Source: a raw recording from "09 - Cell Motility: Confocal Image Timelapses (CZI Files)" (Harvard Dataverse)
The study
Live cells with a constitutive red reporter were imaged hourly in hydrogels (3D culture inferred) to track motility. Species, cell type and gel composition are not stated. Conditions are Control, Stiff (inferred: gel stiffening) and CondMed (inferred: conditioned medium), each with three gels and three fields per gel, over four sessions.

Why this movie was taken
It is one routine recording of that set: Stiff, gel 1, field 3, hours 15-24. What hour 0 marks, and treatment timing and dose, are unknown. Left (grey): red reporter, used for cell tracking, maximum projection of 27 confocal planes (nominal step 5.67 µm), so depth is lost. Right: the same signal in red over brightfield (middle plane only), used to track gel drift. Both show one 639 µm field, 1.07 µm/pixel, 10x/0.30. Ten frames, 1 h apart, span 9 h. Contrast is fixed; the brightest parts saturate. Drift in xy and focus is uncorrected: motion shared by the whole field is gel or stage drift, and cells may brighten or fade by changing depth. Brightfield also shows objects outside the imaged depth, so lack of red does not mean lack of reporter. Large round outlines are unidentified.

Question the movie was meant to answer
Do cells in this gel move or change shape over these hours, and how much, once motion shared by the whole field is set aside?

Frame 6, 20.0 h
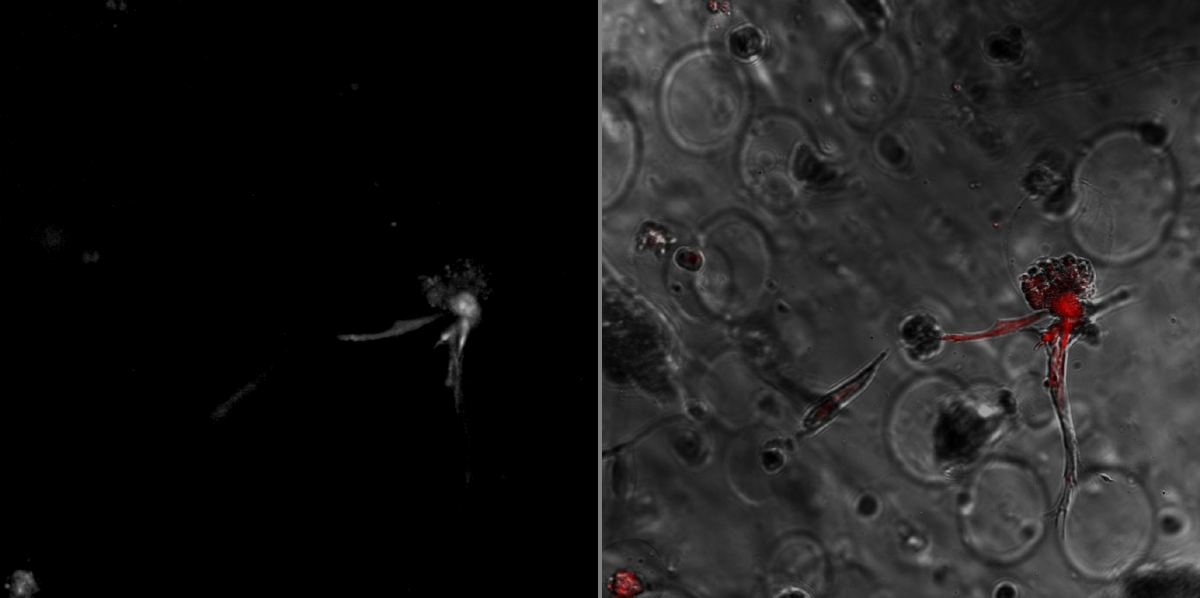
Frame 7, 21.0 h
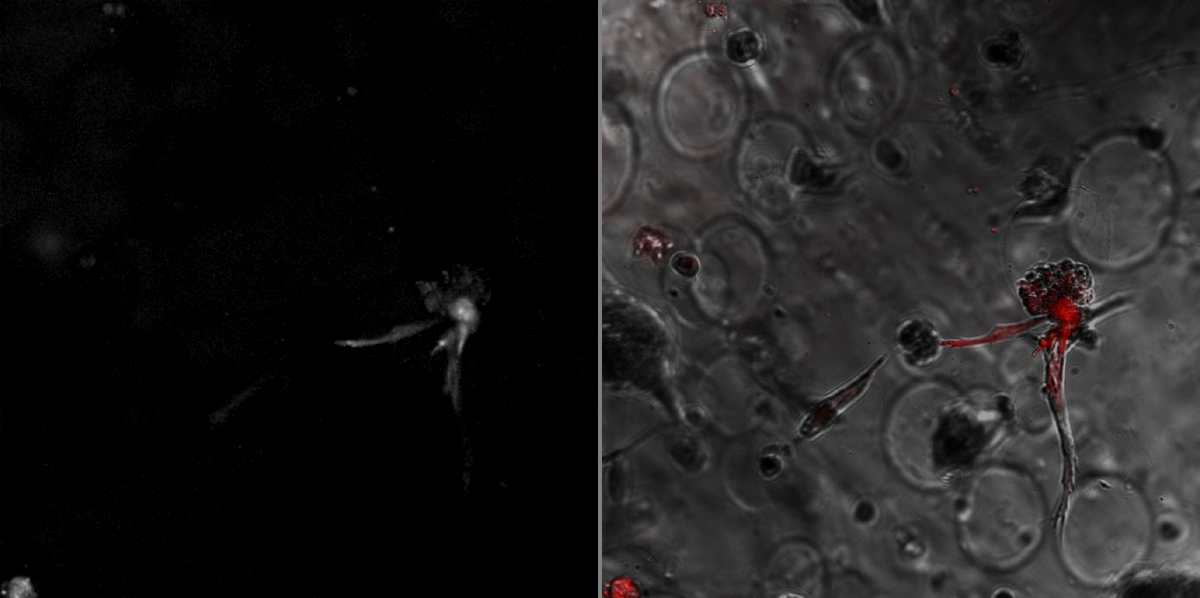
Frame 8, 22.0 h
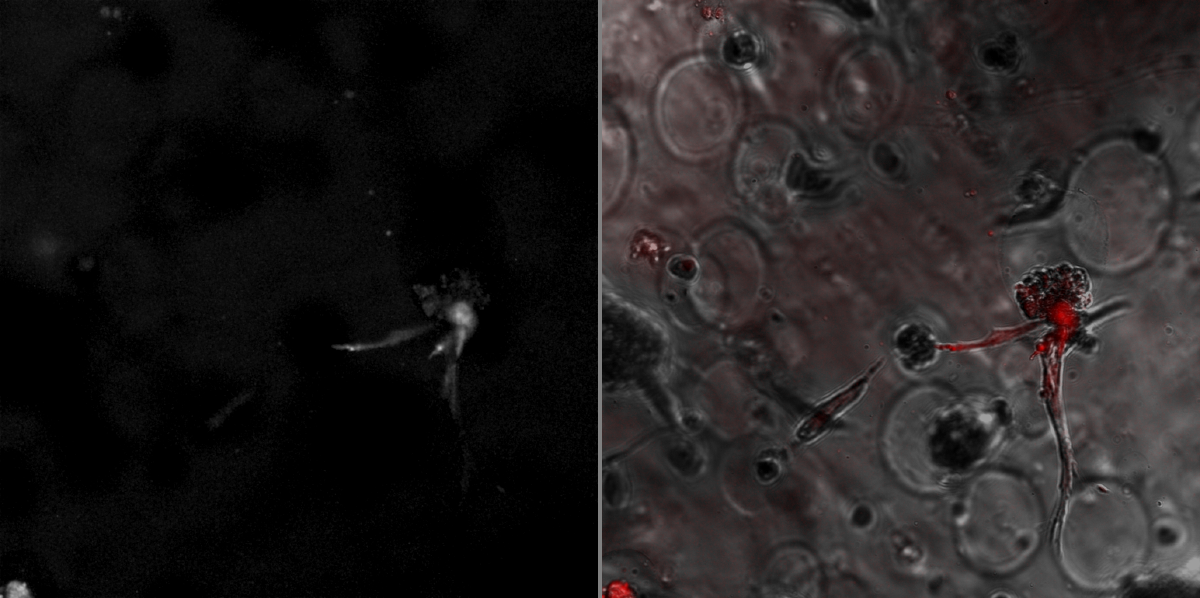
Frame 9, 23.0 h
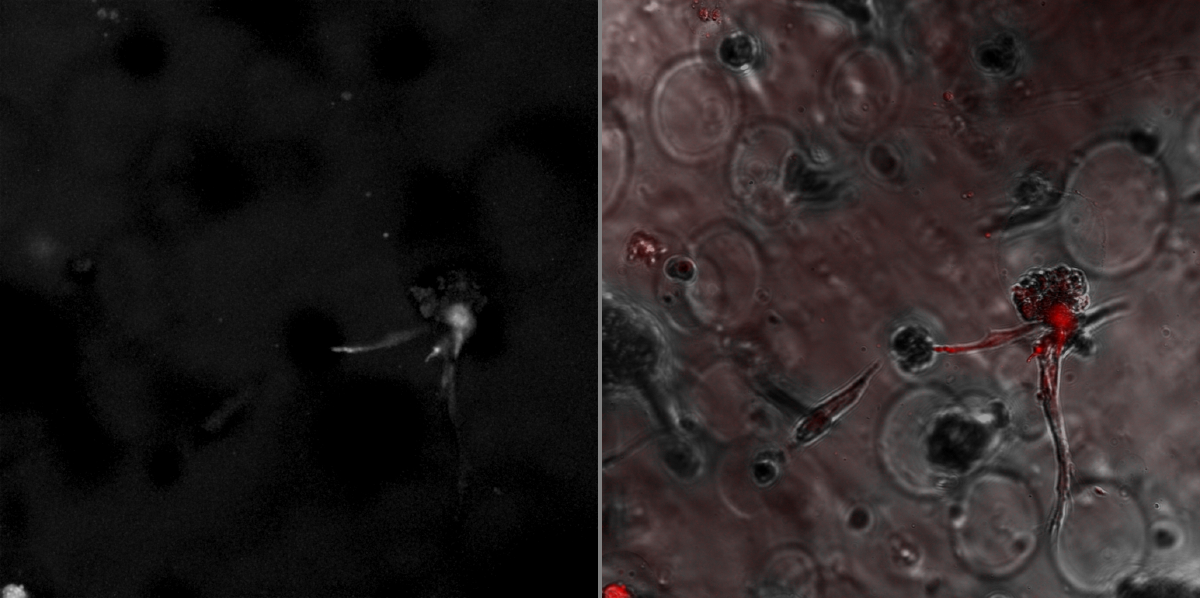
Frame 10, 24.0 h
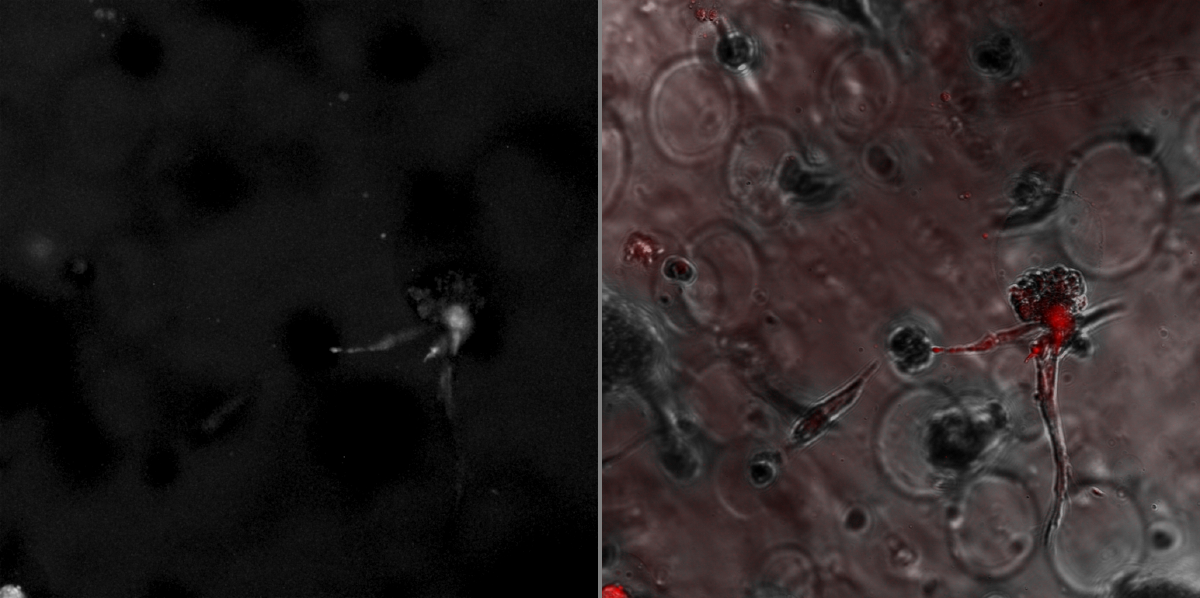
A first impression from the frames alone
A compact cell without reporter signal sends out a long arm in about two hours, then stalls with its body fixed. Seen: the body is compact to 20 h, has a tapering arm at 21 h, a longer and thinner one at 22 h (about 50 µm gained in total, per the notes), and little further gain by 24 h. Its base stays at the outline. Established: actin-driven protrusion can reach this pace. Inference: the long quiet period followed by a burst suggests release from confinement, for example a gap opened by proteolysis or a path along the outline's surface. It is the largest shape change in the field and is invisible to reporter tracking.

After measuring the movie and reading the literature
Rounded cell stretches out within two hours
In a lab gel, one rounded dark body wedged beside a large round outline was seen to become a thin spindle about 90 µm long within roughly two hours while its rounded bulge disappeared from view, which looks like ordinary cell spreading or crawling, although the cause was not tested.

Nothing here tests the cause. There is one event, in one cell, in one movie, seen hourly in one brightfield plane with no depth series, membrane label or inhibitor. What follows is a sound shape change with an inferred explanation.

From 15 to 20 h a rounded dark lobe sits between a granular body and a large blurred outline. Between 20 and 21 h it becomes a tapered arm, by 22 h a thin spindle. With local drift removed, visible length goes from about 40 to 68 to 90 µm and the leading edge advances about 31 then 17 µm. Neighbouring structures hold still: correlation is 0.54 in the arm box, 0.93-0.99 in four others. The brightfield is a single plane, so projection of the fluorescence or averaging cannot have made the arm. Defocus and depth can alter what one plane shows. Blurring the 20 h frame does not reproduce it (residual 15.7, against 2.1 at the rim), but that models blur only; granular sharpness rose in the same step, and no focus-matched pair exists. Local rotation into view remains a live rival.

The 'fixed body' does not hold. The lobe's right flank retreats and the dark centroid moves 23 µm; the upper end moves little. The lobe border fluctuated before 20 h. After 22 h reach is near a plateau; a 16 µm retreat at 24 h by threshold is only 2-3 px by differencing, and a speck confounds it. Dark area grows from 626 to 869 µm², which counts against simple transfer of a fixed mass. It is not clearly the field's largest change. Reporter status is undecidable, since red fades across the movie.

Active elongation at the onset of crawling is my inference (about 70%). The nearest opened paper, PMC3857815, describes fibroblasts that elongate, attach, translocate and release the rear, and HT-1080 cells whose front extends as the body contracts, in degradable PEG gels. What is left as new is one instance beside an outline. Release through a gap is untested, and the arm crosses the thinner outline's projected edge rather than following the visible rim.

By eye and tile ranking, none of five other movies showed a matching arm. A census meant to count bodies missed the known event, so neither rarity nor a link to stiffening can be claimed. The record does not mention it and no paper was found.

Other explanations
1. Pre-existing arm that rotated into view or changed depth (17%; raised from my first draft). For: one plane, out of focus, granular sharpness 7.3 to 10.0 in that step, no focus-matched pair. Against: neighbours stay correlated 0.93-0.99, advance over two steps, blur residual 15.7 versus 2.1. Whole-field refocus is unlikely; local rotation is not excluded.
2. A second cell arriving or overlapping (8%). For: hourly sampling, increased dark area. Against: the lobe clears as the arm grows.
3. Passive extrusion or debris movement (4%). Against: tapered directed growth; viability untested.
4. Registration error (1%). Against: neighbours stay aligned.
Trigger: intermittent spreading, contact guidance along a hidden sphere surface, and release from confinement are not separated. The arm leaves the large outline and crosses the thin one's projected edge by 22 h (by eye), so following the visible rim is not supported.

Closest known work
Nearest: PMC3857815 (opened, passages read): HT-1080 and dermal fibroblasts in MMP-degradable PEG gels, 10-15 min imaging, drift corrected with a non-cellular feature. Fibroblasts move by elongation, attachment, body translocation and rear release; HT-1080s by body contraction with simultaneous front extension. Same: elongation with redistribution of the body in a 3D gel. Differs: known cells and gel, faster sampling, no round outlines, no delayed burst in the passages read. Left as new: only this one instance and its timing beside an outline; no new mechanism.
PMC6863396 (opened, passages read): front protrusion and fast rear retraction in 3D matrix, mechanism tested, fibrillar matrix.
PMC9980292 (opened, passages read): lung fibroblasts in a synthetic lung matrix; related setting only.
PMC6342997, PMC7463699 (not opened; abstract openings): fibroblast protrusions in collagen; polarisation and mass redistribution of spreading fibroblasts.

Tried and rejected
First local registration failed on an unsupported option, redone in a check. An automatic circle fit of the thin outline locked on the granular body and is not used. The kymograph crosses the lobe edge and a pre-existing speck, so extents rest on segmentation and differencing. The census of compact bodies missed the known event and is not used as negative evidence (its flags inspected). The focus-matching test found no close pre/post pair; only its blur simulation is used, as limited evidence. Reporter absence is undecidable because red fades across the field.

